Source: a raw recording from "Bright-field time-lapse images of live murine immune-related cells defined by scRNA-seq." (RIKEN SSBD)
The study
The depositors filmed single live mouse cells without labels, then isolated each with an automated cell picker and assigned its type by single-cell RNA sequencing. One set covers three cell lines (T cell, leukemia, hematopoietic progenitor); the other covers primary peripheral blood mononuclear cells (CD4+ T, CD8+ T and B cells).

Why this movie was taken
It is one of many in the primary blood set, linking a cell's appearance over time to its sequenced type. This cell was typed as CD4+ T. Single panel, greyscale transmitted light, Nikon Ti2-E, 20x objective, one focal plane; no reporter, so brightness is optical contrast and depends on focus. 30 frames, 1 min apart, 0 to 29 min. The field is a 32 x 32 µm crop, enlarged 4x by bicubic interpolation (0.08 µm per pixel as shown; 0.32 µm originally), with fixed contrast. The crop appears re-centred on the cell in each frame (inferred), so travel cannot be read. No treatment, stimulus or control is recorded; medium, temperature and substrate are unknown. It was not chosen for any event.

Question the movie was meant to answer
What do the outline, size and bright-field texture of one live CD4+ T cell look like from minute to minute over about half an hour?

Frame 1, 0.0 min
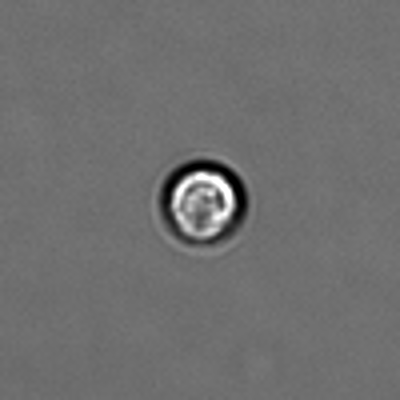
The subject is a single mouse CD4+ T cell from blood, a helper lymphocyte identified afterwards by its transcriptome. In a resting lymphocyte, a large, compact nucleus nearly fills the cell, leaving a thin cytoplasmic shell with a few mitochondria and the centrosome. Beneath the membrane, cortical actin, linked to it by ERM proteins and tensioned by myosin II, supports short microvilli and keeps the cell round in circulation. From other work, chemokines or adhesive ligands such as ICAM-1 can break this symmetry within minutes, giving a leading edge and a trailing uropod, while antigen receptor engagement makes the cell spread. No such cue is recorded here, so the half hour probes baseline behaviour: whether the cell holds its shape, ruffles, polarises or deteriorates.

The cell now appears quiescent and unpolarised. Its outline is nearly circular, roughly 6 to 7 µm across counting the dark edge fringe, a size that fits a small resting lymphocyte rather than an enlarged blast, and it shows no protrusion, uropod or bleb. The smooth, intact rim suggests a sound membrane, though viability is not tested. The mottled interior probably mixes chromatin clumps with overlying organelles; focus also shapes this texture, so nuclear and cytoplasmic structures cannot be separated.

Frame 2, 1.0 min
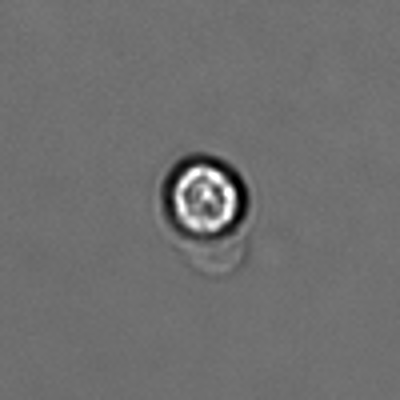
The T cell probably stays round and unpolarised, and the faint lobe now beside it is more likely a second exposure of the same cell than a protrusion. The lobe is roughly 5 µm wide, reaches about 3 µm beyond the body and has very low contrast. The body keeps its size and an almost complete dark rim, so it has visibly given up no volume to the lobe.

The empty background, which should not respond to a cell changing shape, has grain about a fifth finer on the lobe's side of the field. Averaging two exposures would do that, and mosaic software commonly blends overlapping camera tiles (PMC5504007). Other cells in this set show the same faint doubling with finer grain, though the record does not describe tiling.

A real extension is not excluded. It could be a thin lamellipodium pushed out by Rac- and Arp2/3-driven branched actin, or a pressure-driven bleb; in other cells blebs swell for 10 to 30 s and retract over 1 to 2 min (PMC4632591), so one-minute sampling could miss the growth. The reshuffled interior may reflect rotation or focus.

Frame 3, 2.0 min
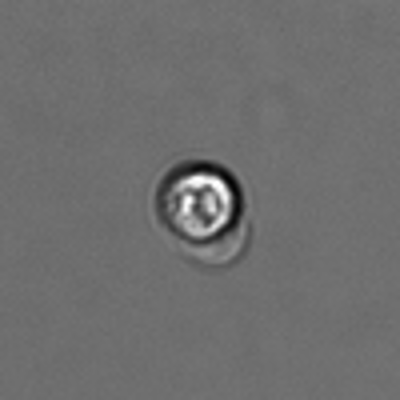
The T cell's body again keeps its round shape and size, with no sign that it is feeding an extension. The faint outline persists on the same side but now reaches only about 2 µm beyond the body, and its base, roughly 6 µm across, wraps further around one flank with a clear, smoothly curved margin.

A margin curved like a whole lymphocyte fits a second exposure of the same round cell, offset less than a minute ago. The background grain is now about 13% finer across the field than at the start, which suits a growing share of a second image. The change in offset could come from the cell drifting between exposures or from imperfect alignment, so it should not be read as protrusion or retraction.

A lamellipodium that broadens as its front retracts, or a bleb being recovered by its cortex, would look similar in outline but would leave empty background unchanged. The body's rim is uneven and its interior rearranged, consistent with rotation or focus.

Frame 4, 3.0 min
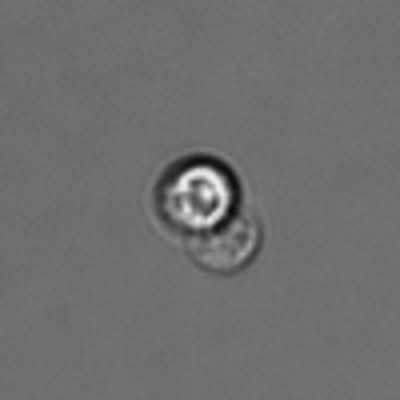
The T cell still looks round, and its second outline now resembles a lymphocyte with contents of its own rather than a sheet of membrane. The outline lies on the same side, reaches a little over 3 µm beyond the body and is about 6 µm across, with a darker margin and mottling inside.

These patches are probably the cell's own granules and chromatin seen again in the second exposure, which is gaining weight: its edge is more than twice as strong as at 1 min, and the background grain is about a fifth finer than at the start. Ruffles or organelles carried into a lamellipodium would not change the grain of empty medium.

The body's rim is broken where the outlines cross, as expected when two images are added, so the break is no evidence of a cytoplasmic connection. A separate pale cell lying beside the T cell would give a similar outline, but it too would leave the background alone. Neither exposure shows a bleb or uropod.

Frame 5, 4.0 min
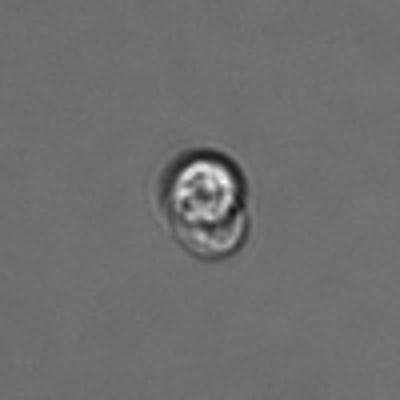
The T cell probably has not contracted; its two exposures simply lie closer together this minute. The pair has shortened from about 10 to 9 µm, the offset has fallen from about 3.7 to 2.9 µm, and its direction has swung by nearly 20°. Both outlines remain rounded and lymphocyte-sized.

Myosin II pulling a nucleated body over a spread lamella would also shorten the pair, but it would not explain why the second outline darkens as the first one's broad rim weakens. That exchange of contrast, with background grain still about a quarter finer than at the start, fits one image being faded into another. Its changing distance and direction may mix real drift between exposures with alignment error.

The second outline can be followed up both flanks of the body because the two images are transparent to each other. The dark patches where they overlap combine both exposures, so they cannot be used to follow chromatin or organelles. A separate overlapping cell is a weaker alternative.

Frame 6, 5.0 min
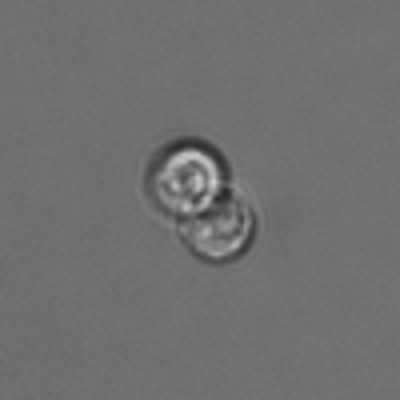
The T cell is now seen twice, as two rounded, lymphocyte-sized outlines whose centres are almost 5 µm apart. The first exposure remains about 7 µm wide; the second is a nearly complete circle 6 to 6.5 µm across with its own rim and mottled interior.

A body of unchanged size could not supply a second volume this large, which rules against a protrusion and against division. Two real neighbours would each keep their own contrast. Instead the first outline's dark rim is about half as deep as at 1 min, the second has deepened until the two are nearly equal, and the empty background is about a quarter less grainy than at the start. An even blend of two exposures predicts all three.

The larger offset can include the cell's movement between exposures, so neither adhesion nor crawling needs to be invoked. The outlines differ in rim thickness, probably because focus or illumination differs between exposures. If they are one cell, which outline was sequenced is no longer a question, although the record itself does not confirm the blending.

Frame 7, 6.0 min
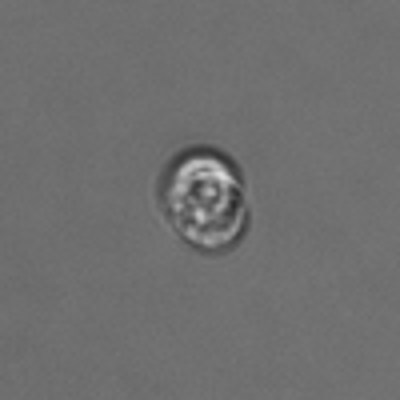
The T cell's two exposures overlap more closely again, so the apparent merging is probably not a cell movement of its own. The pair has shortened from about 11 to 9 µm and the offset between centres has fallen from nearly 5 to about 2.7 µm, while both outlines keep their curvature.

A fine arc inside the rounder outline is the other exposure's edge showing through, and a notch marks where the rims cross. Solid cells this close would have to lie at different heights or flatten against each other; superimposed images of one cell need neither. The background remains about a quarter less grainy than at the start, so the blend is still near its midpoint.

By calculation, a free lymphocyte-sized cell can diffuse a couple of micrometres in a minute, so drift between exposures could change the offset by this much, as could alignment error. The crowded interior adds both exposures together and says little about nuclear or organelle movement. A retracting lamella or loosely tethered neighbour now has little support.

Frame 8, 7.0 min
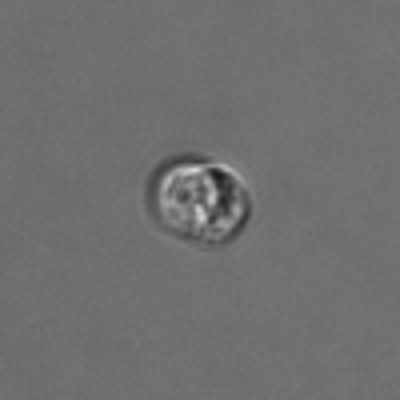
The T cell shows no sure change of shape; the direction between its two exposures has swung by some 40° while the pair stays about 9 µm long. The offset is still only 2 to 2.5 µm, so most of each outline lies over the other.

A curved bright edge bordered by a dark crescent crosses the interior and probably marks one exposure's boundary seen through the other. The nearly smooth flank could suggest a polarised cell with a cytoplasmic cap, but two lymphocyte-sized discs this close would leave a notch of only about 0.2 µm, too small to resolve here.

A real pair of cells pivoting around a loose contact would also change direction like this. It would not keep the empty background about a fifth less grainy than at the start, so independent drift between exposures, or alignment error, is the simpler explanation. The heavy overlap makes this the least useful minute so far for reading chromatin, organelles or the true outline of the cell.

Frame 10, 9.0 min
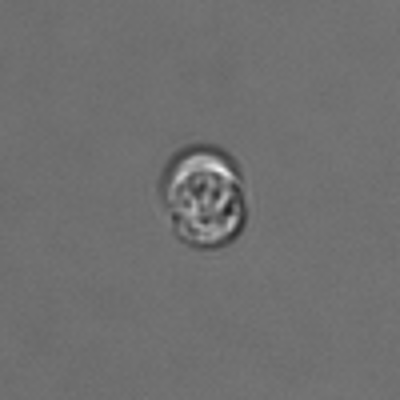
The T cell remains round in its newer exposure, which shows a nearly complete margin and mottled interior at 8 min with no bleb, lamella or uropod. The older exposure survives as a smoother crescent with a broad dark fringe, so what looks like a clear cytoplasmic cap is probably the same cell in a different focus or illumination.

The direction between the two swings about 50° over two minutes, and the offset wanders between roughly 2 and 3 µm instead of staying fixed. An adhesive contact would hold the spacing more steadily, so the images give no reason to propose one.

The finer background grain persists and its gradient has reversed: the newer outline's side of the field is now the coarser side. That suggests the newer exposure has become the larger part of the blend, as its sharper granules also suggest. The rearranged interior still mixes both exposures, so rotation of the nucleus or movement of organelles cannot be separated from the changing overlap.

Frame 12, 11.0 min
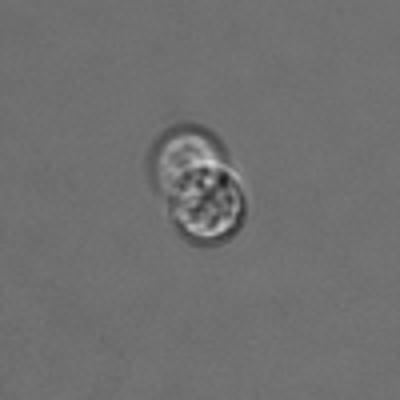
The T cell's newer exposure remains round and close to 7 µm wide, with sharp granules and an almost complete rim, so the cell itself shows no sign of polarising. The older exposure now lies further to one side: the offset grows from about 2.2 to nearly 4 µm, mostly in the second minute, and the pair lengthens to just over 10 µm.

The older outline is also a full, lymphocyte-sized circle with faint curved texture, perhaps a nuclear edge or organelles. It is therefore neither an empty ghost nor a clear lamella, but probably the same cell's contents seen in less favourable focus or illumination.

Its rim keeps weakening while the newer outline's strengthens slightly, and the background grain starts to coarsen again. This exchange suits a blend leaving its midpoint and now weighted toward the newer image. Separating neighbours would not restore the grain. The larger offset may include drift of the cell between exposures, but it does not show that a contact has loosened.

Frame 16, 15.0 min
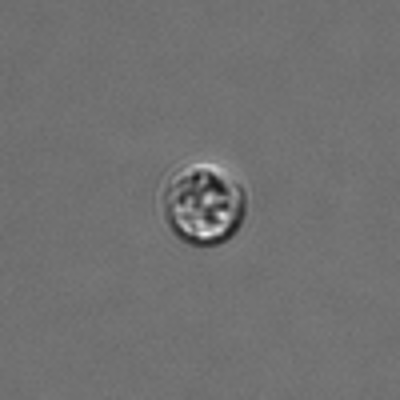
The T cell is again seen once, as a round, unpolarised lymphocyte about 6.5 µm wide without blebs. The outline that fades away is the one present at 0 min, and the one that remains is the one first seen at 1 min. As they are probably two exposures of one cell, no neighbour needs to have left.

The older outline loses contrast over about three minutes while staying 3 to 4 µm from the newer one, whose rim strengthens. Over the same minutes the background grain returns almost to its starting level. Lysis, a departure upward or a cell hidden underneath would not explain that recovery; the end of a blended zone between camera tiles would.

The grain gradient suggests a blended zone roughly 100 µm wide, which the cell crossed at about 7 µm/min. Because it stays round, flow or stage drift is a likelier cause than crawling. The thinner rim, now darkest on the flank opposite to that at 0 min, probably reflects different focus or illumination rather than cell remodelling.

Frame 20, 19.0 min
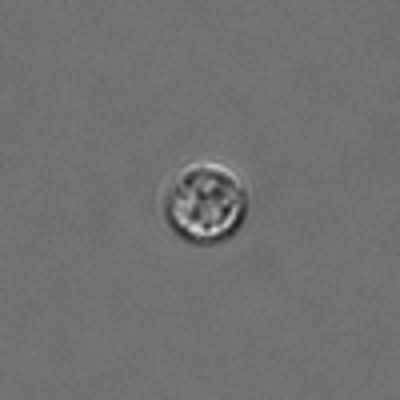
The lymphocyte stays round and unpolarised for these four minutes, keeping a width of about 6.5 µm with no lobe, bleb or uropod. Its cortical tension is probably balanced around the cell, with no spreading or sustained protrusion of the kind that chemokine or receptor engagement produces in other work.

Its dark patches and bright granules rearrange every minute inside this steady outline, and no single turn in the plane of the image maps one minute's pattern onto the next. The cell is probably tumbling in three dimensions, which would mean it is only weakly attached: by calculation, thermal rotation of a free cell this size could reach roughly 40° per minute, less near a surface. Organelle movement or focus shifts could contribute.

No second outline returns, and the background grain stays at its full, single-exposure level. One flank of the rim remains darker than the other while the contents change, which suggests uneven illumination rather than a polarised cortex.

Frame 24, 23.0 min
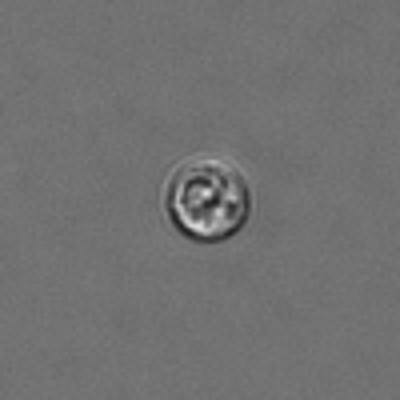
The lymphocyte remains quiescent for another four minutes, holding a round outline about 6.5 to 7 µm wide without a lobe, bleb or uropod. Its steady width gives no sign of the swelling or shrinkage expected if volume control were failing, though viability is still untested.

Its dark patches change places every minute, and no patch can be followed long enough to measure a turn. Tumbling remains likely, but organelle movement and focus could also contribute. By 23 min a curved dark band surrounds a bright spot off-centre. It might be the edge of a nuclear indentation or clumped chromatin, but one unlabelled frame cannot identify it.

The dark rim stays strongest on the same flank and weak or missing on the opposite one throughout, even as the contents beneath it change. A marker of cell polarity would be expected to turn with a tumbling cell, so this fixed asymmetry still points to illumination and does not indicate a front and rear.

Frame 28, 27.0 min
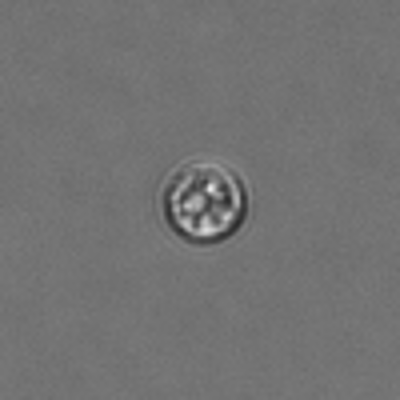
The lymphocyte remains round and unpolarised for another four minutes, about 6.5 to 7 µm wide, with no sustained protrusion, bleb or uropod. Its cortex evidently keeps an even shape, and nothing suggests activation or failing volume control.

Its interior again looks different every minute. The curved dark band seen at 23 min is gone a minute later, so it offers little support for a nuclear indentation; the pale, rounded patch now off-centre may be equally short-lived. Patches about 0.5 µm wide near the cell's edge would shift by their own width in a turn of roughly 10°, so slow passive tumbling could produce this reshuffling. Organelle movement could add to it, but a dead cell would tumble too, so the changing texture does not show viability.

The dark rim weakens around much of the cell at 26 min and recovers by 27 min without a clear change in width. A brief focus shift probably explains this better than any change in the membrane or cortex.

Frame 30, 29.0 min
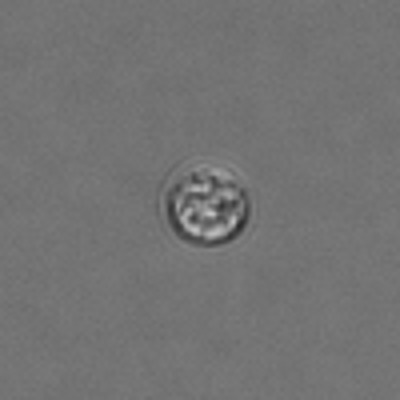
The lymphocyte ends the half hour as it began, round and unpolarised. It keeps a width of about 6.5 to 7 µm, with no sustained protrusion, bleb or uropod, so its cortex and volume appear stable.

The pale patch seen at 27 min is gone a minute later and the granules reshuffle again, which still fits slow tumbling of a weakly attached cell. The rim fades at 28 min, mostly on one flank, and recovers only partly by 29 min. By calculation, a settled cell this heavy would bob only about 0.1 µm thermally, so a focus shift is likelier than a change in the cell's height, perhaps with rotation bringing an off-centre nucleus nearer one edge.

No second outline returns. The early doubling was therefore probably one round cell recorded in two blended exposures, rather than T-cell activation or a passing neighbour. On that reading the same cell is in view from start to end and is the likely source of the CD4+ transcriptome, although viability and that link are not tested here.

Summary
A resting CD4+ T cell stays round because tensioned cortical actin encloses a large nucleus. From other work, chemokine or adhesive cues can polarise it within minutes, and receptor engagement makes it spread. None was recorded here.

At 0 min one round, unpolarised lymphocyte about 7 µm wide, counting its dark fringe, is visible. From 1 to 14 min a second, equally round outline lies 2 to 5 µm away. It gains contrast while the first loses it, until only the second remains at 15 min. This looks like a protrusion or a visiting cell, but is probably the same cell in two blended exposures. The grain of the empty background falls by about a quarter midway and recovers when the doubling ends, which a cell event could not cause. Overlapping camera tiles joined across a seam would explain it.

The cell stays round, about 6.5 to 7 µm wide, to 29 min without a sustained protrusion, bleb or uropod. That fits the size of mouse blood CD4+ T cells, which average 156 fL, a sphere about 6.7 µm wide (PMC5532204). Its interior pattern changes every minute, probably through tumbling, with focus or organelle movement contributing.

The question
The movie answers in good part. From 15 to 29 min one lymphocyte keeps a nearly circular outline and steady width while its granular texture reshuffles each minute; the 19 and 29 min frames show this well. From 1 to 14 min each outline separately looks round, but their sum, as at 4 and 7 min, must not be used to measure shape, area or texture.

The thick dark rim at 0 min and the thinner one at 15 min, darkest on opposite flanks, probably reflect focus and illumination in different tiles, so they do not show that the cell was exchanged. The record does not mention tiling, and viability and the link to the CD4+ transcriptome are not tested by the images.

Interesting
1. The apparent partner is probably the cell itself. Confidence is high that two exposures are averaged, because the grain changes smoothly along one axis only, and moderate to high that they show one cell. Two CD8+ T cells and a B cell in this set show similar doubling with the same loss of grain, and in all four the blended zone is roughly 100 µm wide. The unstitched tiles and their acquisition times would settle it. Frames with reduced grain could be flagged before shape is linked to transcriptome.

2. The cell seems to travel while round. The grain gradient implies that it crossed the blended zone at about 7 µm/min. The three other cells appear to move the same way, so flow or stage drift is likelier than crawling. Confidence is low to moderate. Fixed beads in the same wells would give the passive drift.

3. The texture reshuffles inside a stable outline, and no in-plane turn matches one minute to the next, suggesting a weakly attached cell tumbling in three dimensions. Confidence is moderate for tumbling, low for active organelle movement. Image nuclear and mitochondrial dyes in 3D every few seconds, with a viability dye and fixed controls.

